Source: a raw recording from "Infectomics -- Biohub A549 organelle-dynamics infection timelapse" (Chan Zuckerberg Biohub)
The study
The archive films live A549 human lung adenocarcinoma cells carrying fluorescent organelle reporters, with or without Zika or Dengue virus, by combined label-free and light-sheet microscopy. With this marker it holds 8 uninfected fields and 8 Zika fields (MOI 5).

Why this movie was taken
It is one of the uninfected control fields (well B1; no virus or vehicle added), for comparison with infected wells. Top: fluorescence, green = G3BP1, a cytosolic protein that gathers in stress granules. A viral sensor (magenta) is listed, but this well shows only background there, so these cells appear to lack it. Bottom: label-free phase of the same field, one plane. 100 frames, 10 min apart, from 15 h to 31.5 h after the other wells were infected (taking the archive's clock as the first frame); 0.189 µm per pixel. Fluorescence is a projection that may not span the cells' whole depth, reduced in size, with gamma 0.7 and fixed contrast; the brightest parts can saturate. Bleaching, drift and focus are uncorrected. Fields of one well may overlap. The recording was not chosen for what it shows and may be uneventful.

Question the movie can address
How are G3BP1 and the shape and behaviour of uninfected cells distributed over time, and does either change?

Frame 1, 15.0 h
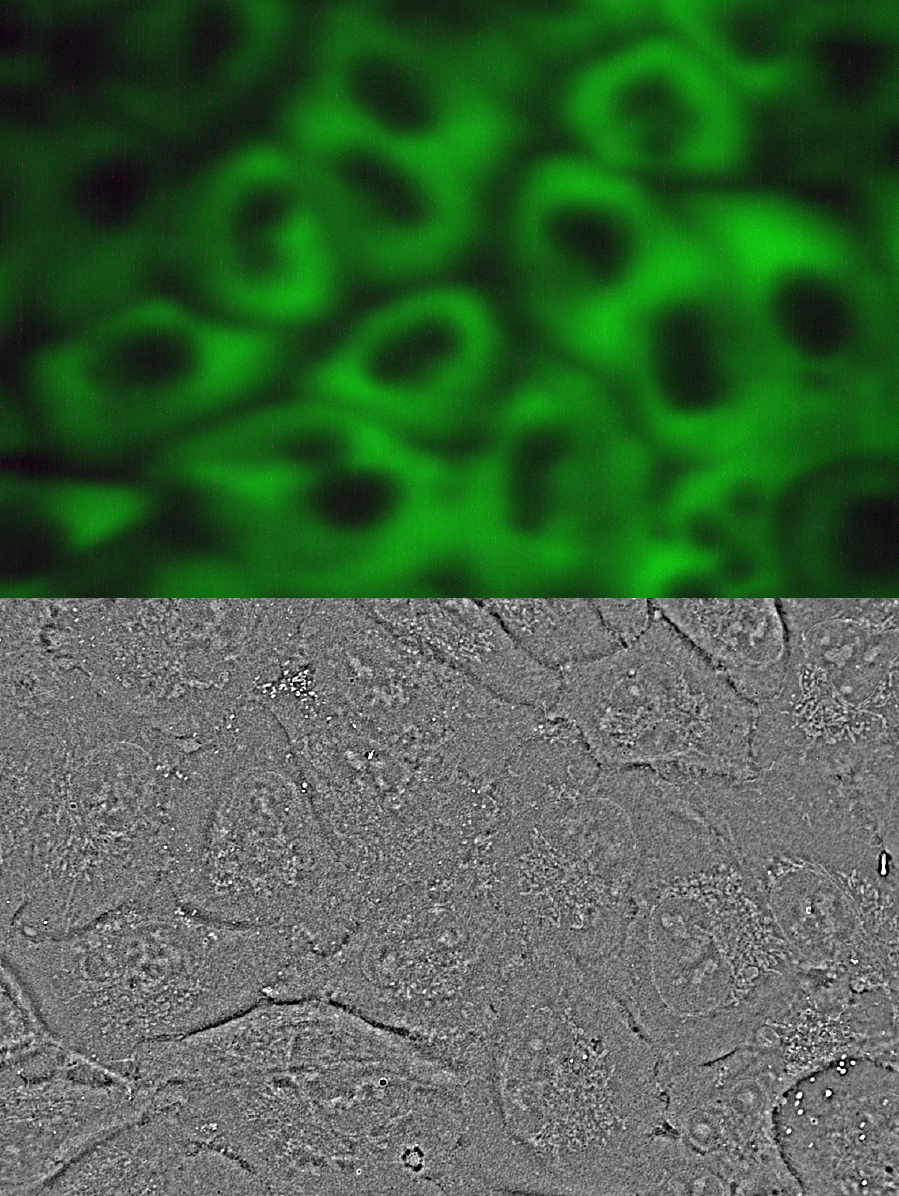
These A549 lung carcinoma cells form a nearly confluent epithelial-like sheet, and each carries a reporter for G3BP1, an RNA-binding protein of the cytosol. In other work, G3BP1 stays dispersed while translation runs normally. When stress stalls initiation and polysomes release their mRNA, the exposed RNA and G3BP1 condense together into stress granules. This uninfected well therefore sets the baseline: how often granules form, and how the cells move, divide or die, without Zika virus.

The first fluorescence plane is out of focus, so it gives only the coarse pattern. G3BP1 fills the cytoplasm and is largely excluded from the nuclei, which stand out as dark ovals. Granules of normal size would be lost in this blur, so whether any are present cannot be judged yet. Reporter level differs between neighbours, probably through variable expression and cell thickness.

Phase contrast, which comes from refractive index, shows flattened cells with intact nuclear outlines, nucleoli and granular perinuclear organelles, some meeting at ridged borders. Two cells near the lower right corner differ: one has several small G3BP1-poor compartments, which match rounded bodies in phase and may be a fragmented nucleus or vacuoles; its smooth-edged, dim neighbour contains refractile droplets, perhaps lipid or vesicles. No mitotic cell is evident.

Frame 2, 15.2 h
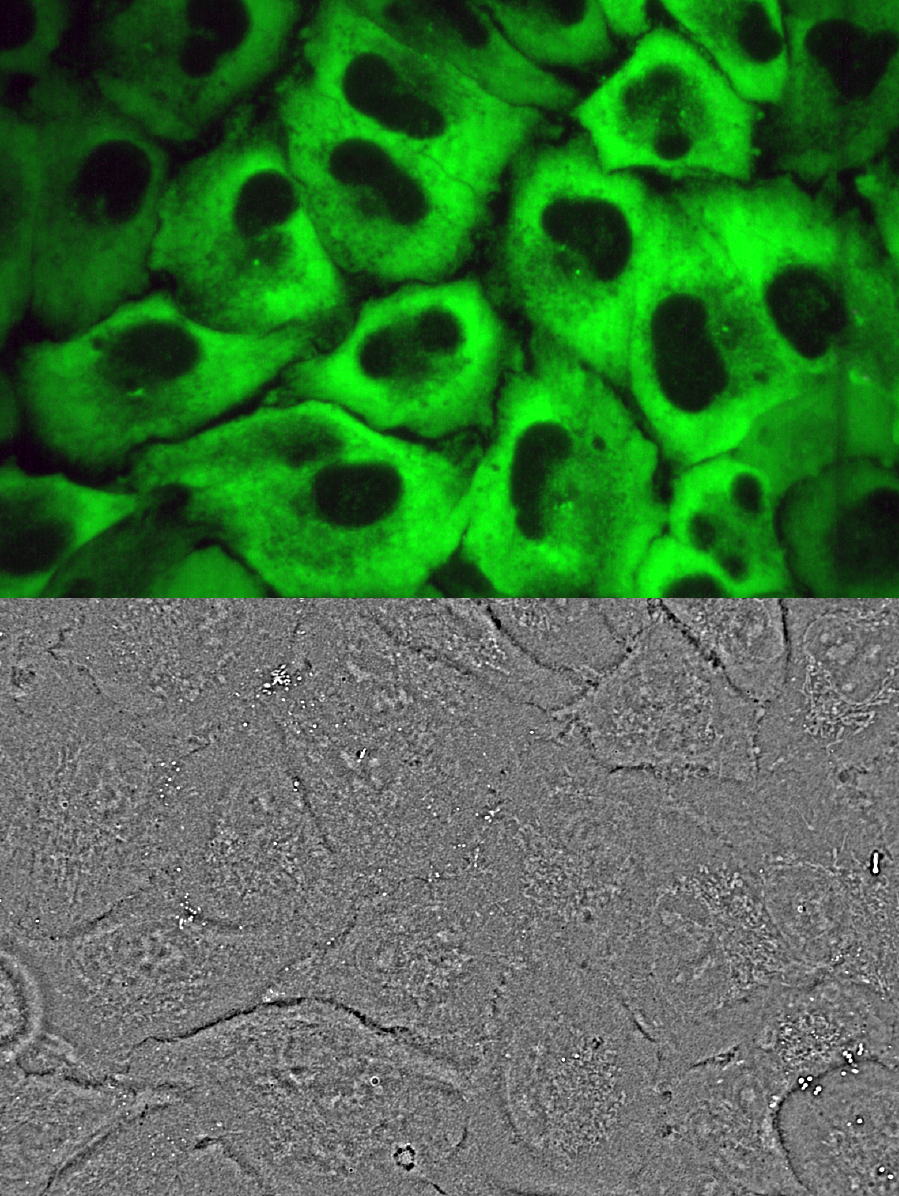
G3BP1 is still dispersed through the cytoplasm and kept out of the nuclei, so nothing here suggests a stress response. The fluorescence has come into focus, so its brighter, crisper look is not new expression or redistribution in ten minutes.

The sharper view shows what the blur hid: several cells hold one or a few tiny G3BP1-channel puncta beside the nucleus, often within a cytoplasmic zone poorer in G3BP1 and facing a nuclear indentation. That is where the centrosome and Golgi usually sit, and membranes there probably exclude cytosolic protein. The puncta could be small condensates, reporter in lysosomes or autofluorescence; they are too few and too clustered to resemble a typical stress-granule response.

The compartments in the lower-right cell exclude G3BP1 with smooth outlines, favouring a lobed or fragmented nucleus, though vacuoles remain possible. At the left edge, a rounded, haloed cell has appeared in phase, perhaps entering mitosis or detaching.

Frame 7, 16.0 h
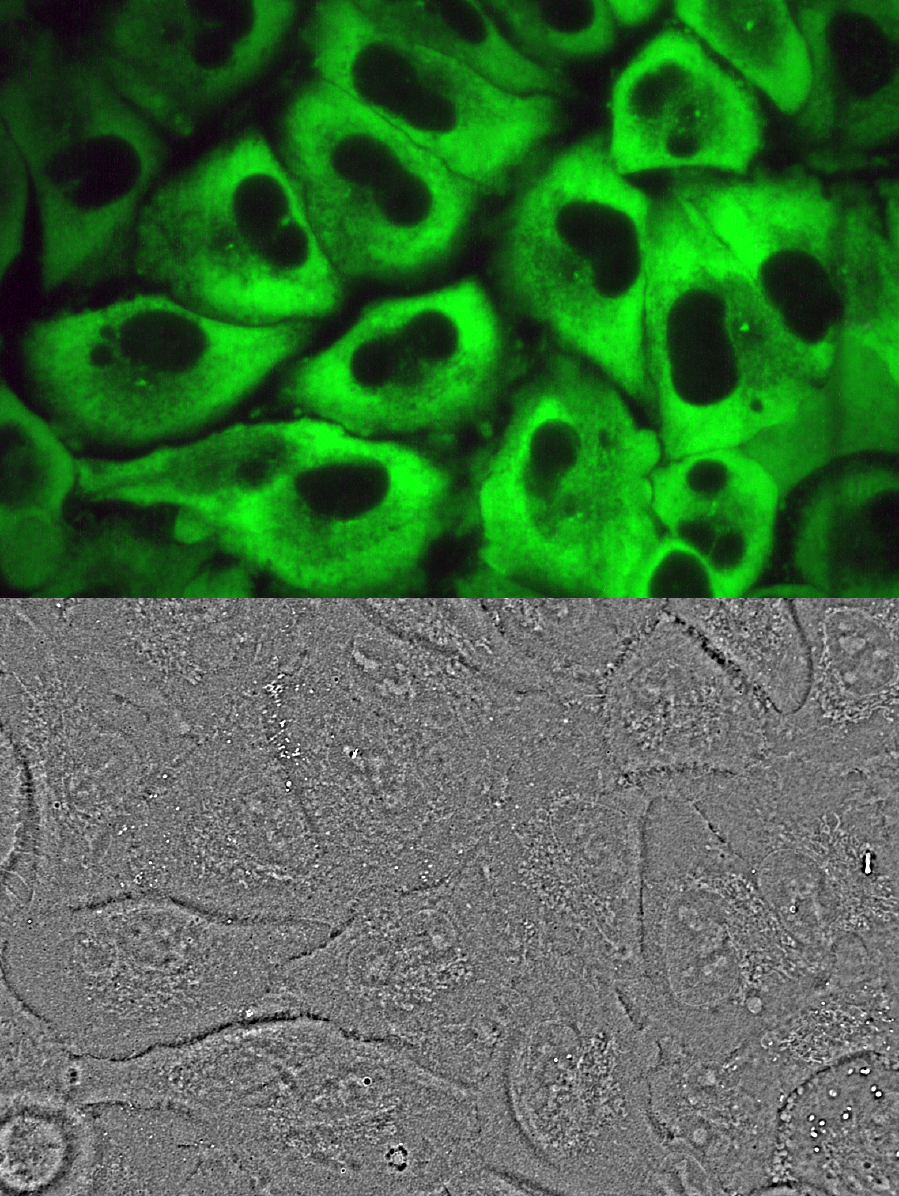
The sheet is remodelling while G3BP1 stays dispersed, and one cell at the left edge probably enters mitosis without a granule response. The few juxtanuclear puncta persist for 50 minutes without a sustained gain in number or size, which fits a resident structure or stable deposit better than a developing stress response.

The left-edge cell is spread with a clear nucleus at 15.5 h. By 15.7 h a body without nuclear exclusion occupies its place, and by 16.0 h this is a haloed sphere, fitting nuclear envelope breakdown and rounding. The cell that was rounded just above it meanwhile flattens around a hazy nucleus, so it is probably respreading, although ten minutes between frames leaves the two identities less than certain.

One cell left of centre changes nuclear shape: its rounded nucleus becomes more lobed, and a thin strand of G3BP1-containing cytoplasm enters the cleft. Cytoskeletal forces probably fold a flexible nucleus, though nuclear rotation could contribute. Its lower-left neighbour holds small G3BP1-free bodies beside its nucleus, possibly micronuclei, nuclear lobes or vacuoles.

The large lower cell seems to gain a tail, but a fainter G3BP1-poor oval near it suggests an elongated neighbour overlapping there, and the tail may be that cell's. Gaps between cells look wider, which a shift in the fluorescence plane may exaggerate.

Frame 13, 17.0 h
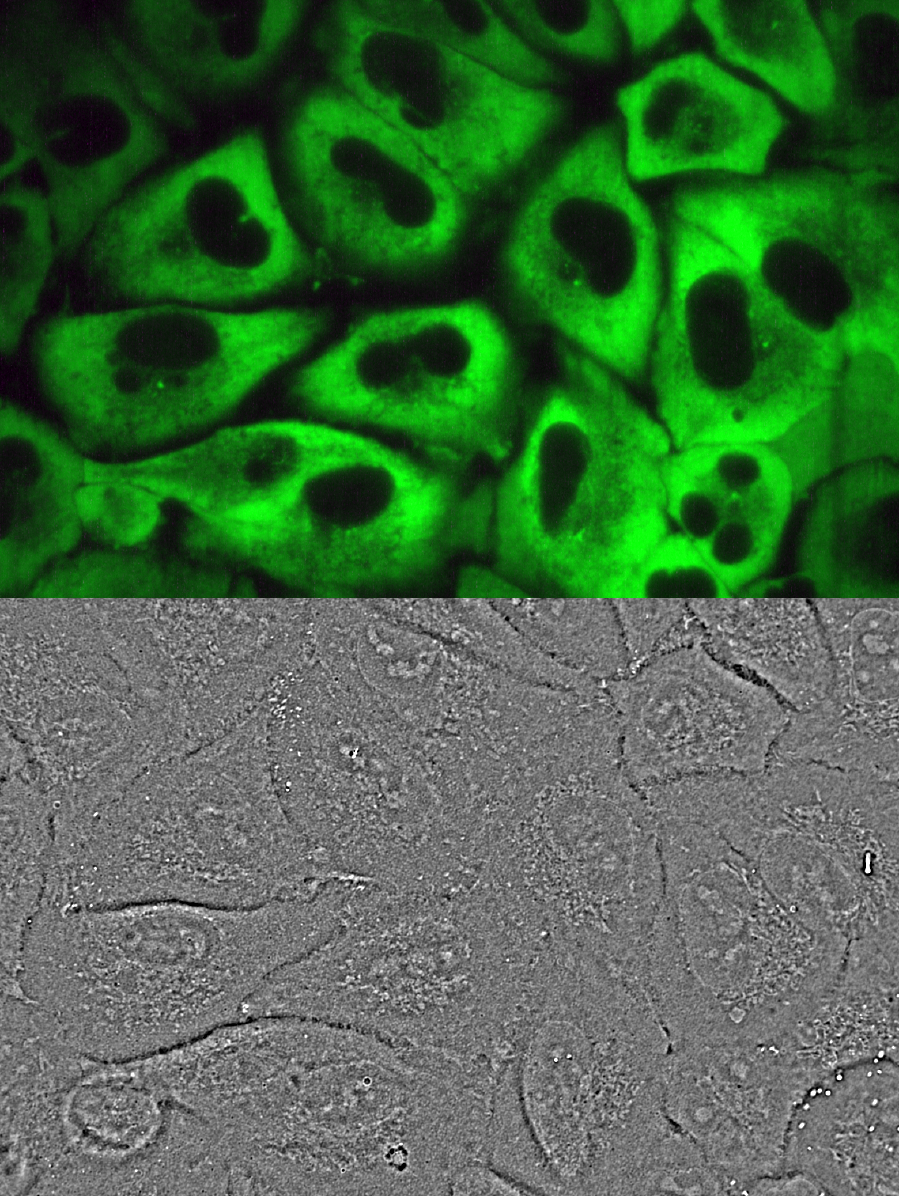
The sheet keeps rearranging without a stress-granule response: G3BP1 stays dispersed, and the few juxtanuclear puncta persist without multiplying. The apparent widening of gaps between cells largely comes and goes with focal plane, since thin G3BP1-containing lamellae reappear in them, so it is not evidence of general retraction.

The rounded cell at the lower-left edge probably divides. Its sphere elongates at 16.3 h, and by 16.5 h two rounded bodies lie side by side, one of them cut by the field edge. The inner one has a beaded, probably blebbing margin at 16.8–17.0 h, loses its strong halo and settles as a small, flatter G3BP1-positive cell, as a respreading daughter would, although no chromosomes are visible. Higher on the same edge, another cell on retraction fibres is rounded and haloed at 16.3 h and spread with a clear nucleus by 17.0 h, so it too may be leaving mitosis.

The upper-right cell becomes more angular, with concave edges between pointed corners, suggesting contractile tension between adhesions. The nucleus left of centre becomes more bean-shaped, though its cleft fluctuates. Beside the large lower cell, the second G3BP1-poor oval is clearer and is perhaps the nucleus of an elongated cell overlapping it. The lower-right cell's three compartments remain distinct, consistent with a stable multilobed or multinucleate state.

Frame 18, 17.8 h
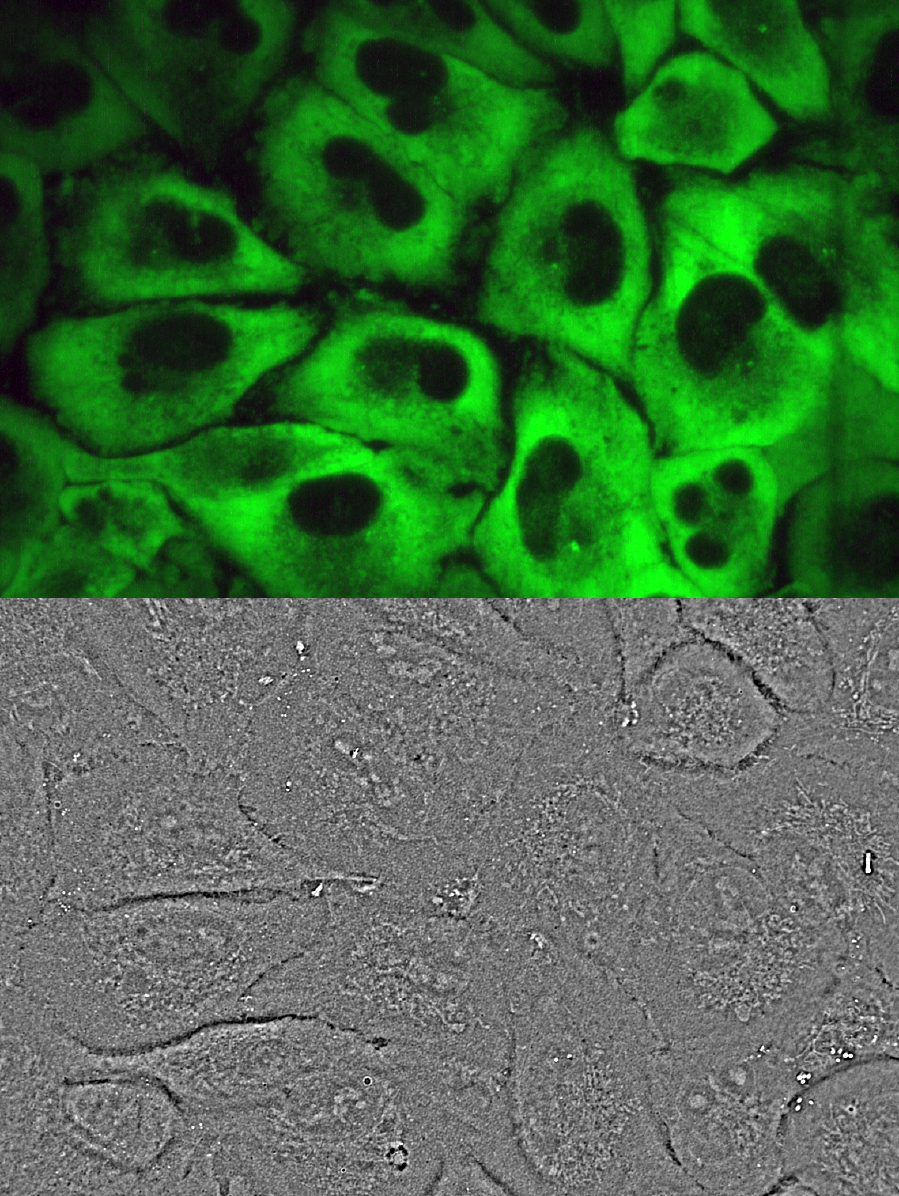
The sheet continues to remodel at baseline: G3BP1 stays dispersed and the few puncta remain juxtanuclear. In the lower-central cell, the nucleus bends from an elongated oval into a bean, with a small punctum in or near its concavity. Such an indentation fits centrosome- and cytoskeleton-linked forces on the nucleus, though nothing here labels those structures.

The small lower-left cell flattens further and becomes polygonal in phase, as a young daughter would after its probable division at the field edge. The upper-right cell does the opposite: its concave edges straighten or bulge, its outline becomes more compact and its phase border thickens. It is probably releasing adhesions and growing taller, which would also put more cytoplasm over the nucleus and blur its dark outline. Mitotic entry is possible, but no condensed chromosomes are visible.

Left of centre, one cell loses its upper point while its neighbour extends a ragged edge toward that space, suggesting coupled retraction and spreading, although a focus shift exaggerates the lamellae. The central bilobed nucleus fades on one side, more likely through tilt or focus than loss of a lobe.

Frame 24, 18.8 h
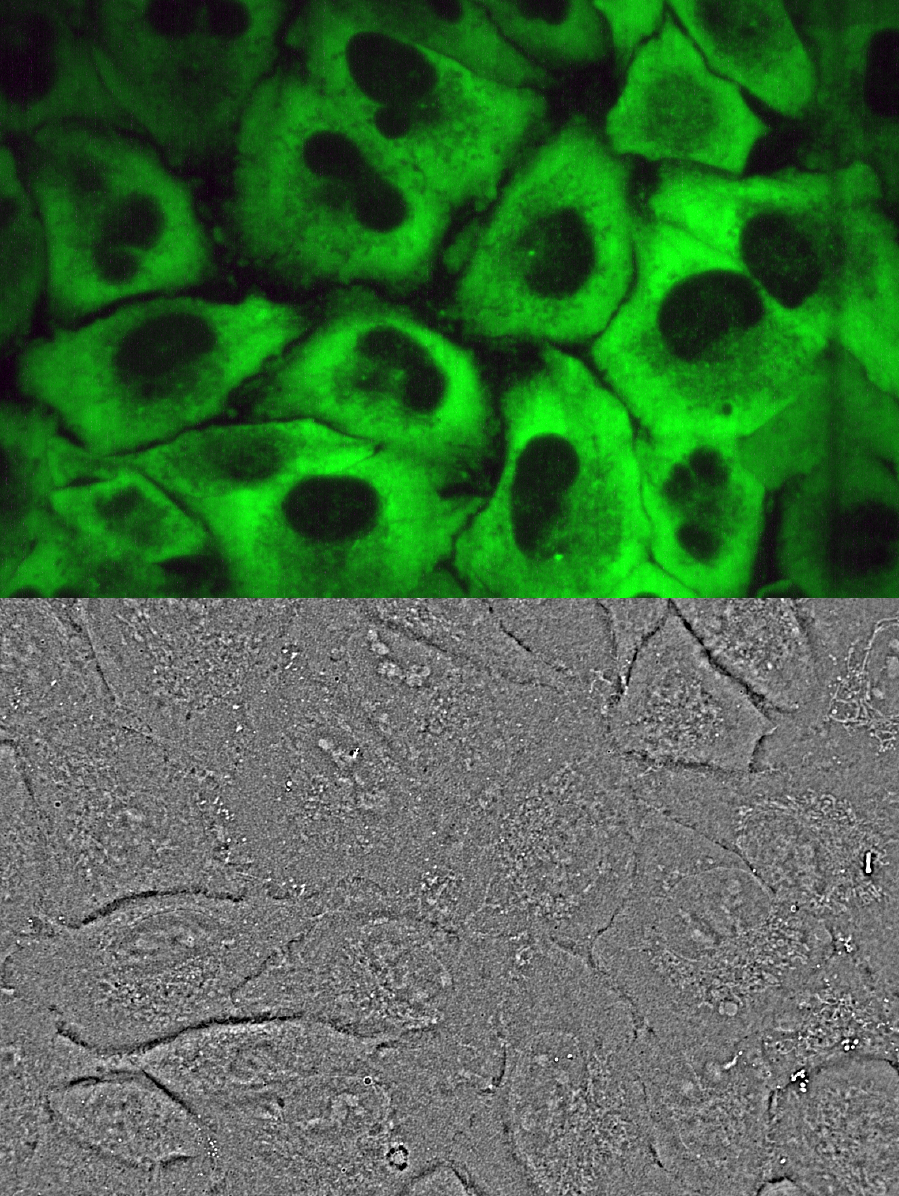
The cells keep exchanging space by local retraction and spreading, still without a granule response: the same few puncta persist. The upper-right cell draws its edges concave again and regrows a sharp upper corner, so its compaction was a transient loss of adhesion. This weakens my suggestion of mitotic entry.

Left of centre, a cell withdraws its long right-hand tail over about half an hour and becomes compact, probably as its rear adhesions release. Its nucleus ends up deeply cleft, with cytoplasm entering the notch. The central cell's faded nuclear lobe returns as part of a curved nucleus, supporting tilt or focus over lobe loss. In the cell above and to its right, the punctum comes to overlie the nuclear outline, probably because the nucleus shifts or rotates beneath it.

The upper compartments of the lower-right cell crowd together, consistent with mobile lobes of one nucleus. Below the large right-hand nucleus, a small G3BP1-free hole sharpens where phase shows a round body, probably a vacuole or lipid droplet.

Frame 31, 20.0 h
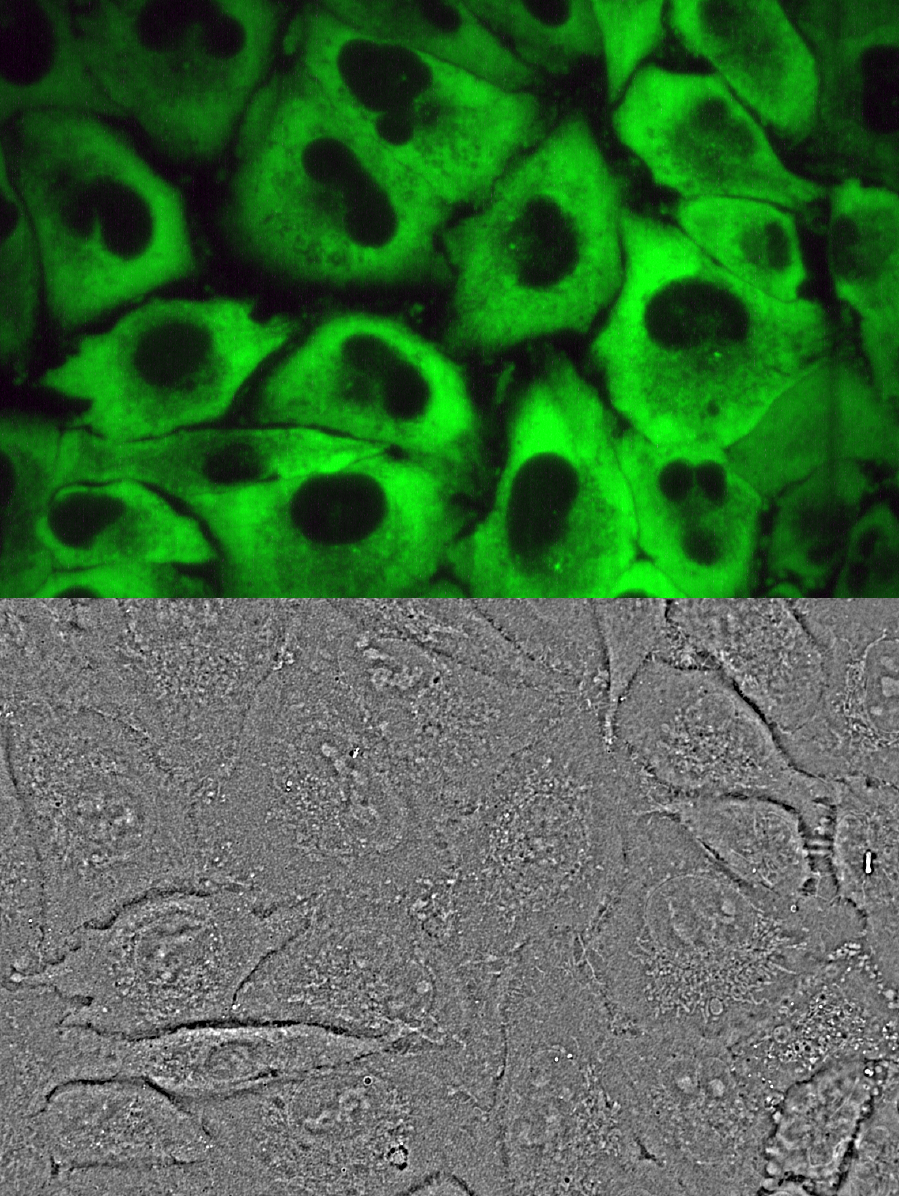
The sheet is proliferating: two cells on the right divide within about ten minutes of each other, and G3BP1 stays dispersed throughout. In the cell beside the large right-hand nucleus, the dark nucleus gives way to G3BP1 between 19.2 and 19.3 h as the cell draws in, which fits nuclear envelope breakdown and leaves a ragged G3BP1-poor figure, probably condensed chromosomes. Phase shows them gathered by 19.5 h and split into two facing sets at 19.7 h, so the cell is then in anaphase. By 19.8 h two small cells stand apart, the outer one with a ragged, probably blebbing edge. Each now has a small G3BP1-poor nucleus, and fine strands span the gap, probably retraction fibres.

The lower-right corner cell divides too. It rounds up at 19.2 h as its nuclear exclusion fades, holds a ragged G3BP1-poor mass at 19.3–19.5 h, and by 19.7 h is two blebbing cells, each with a slender G3BP1-poor bar of chromatin. A dark boundary separates the daughters at 19.8 h, with the outer one cut by the field edge.

Elsewhere, puncta remain few and juxtanuclear. A border is emerging between the large lower cell and a long horizontal cell above it, each with its own nucleus, so the second G3BP1-poor oval belongs to that neighbour. The small lower-left cell now shows a larger, clear nucleus, consistent with continued flattening.

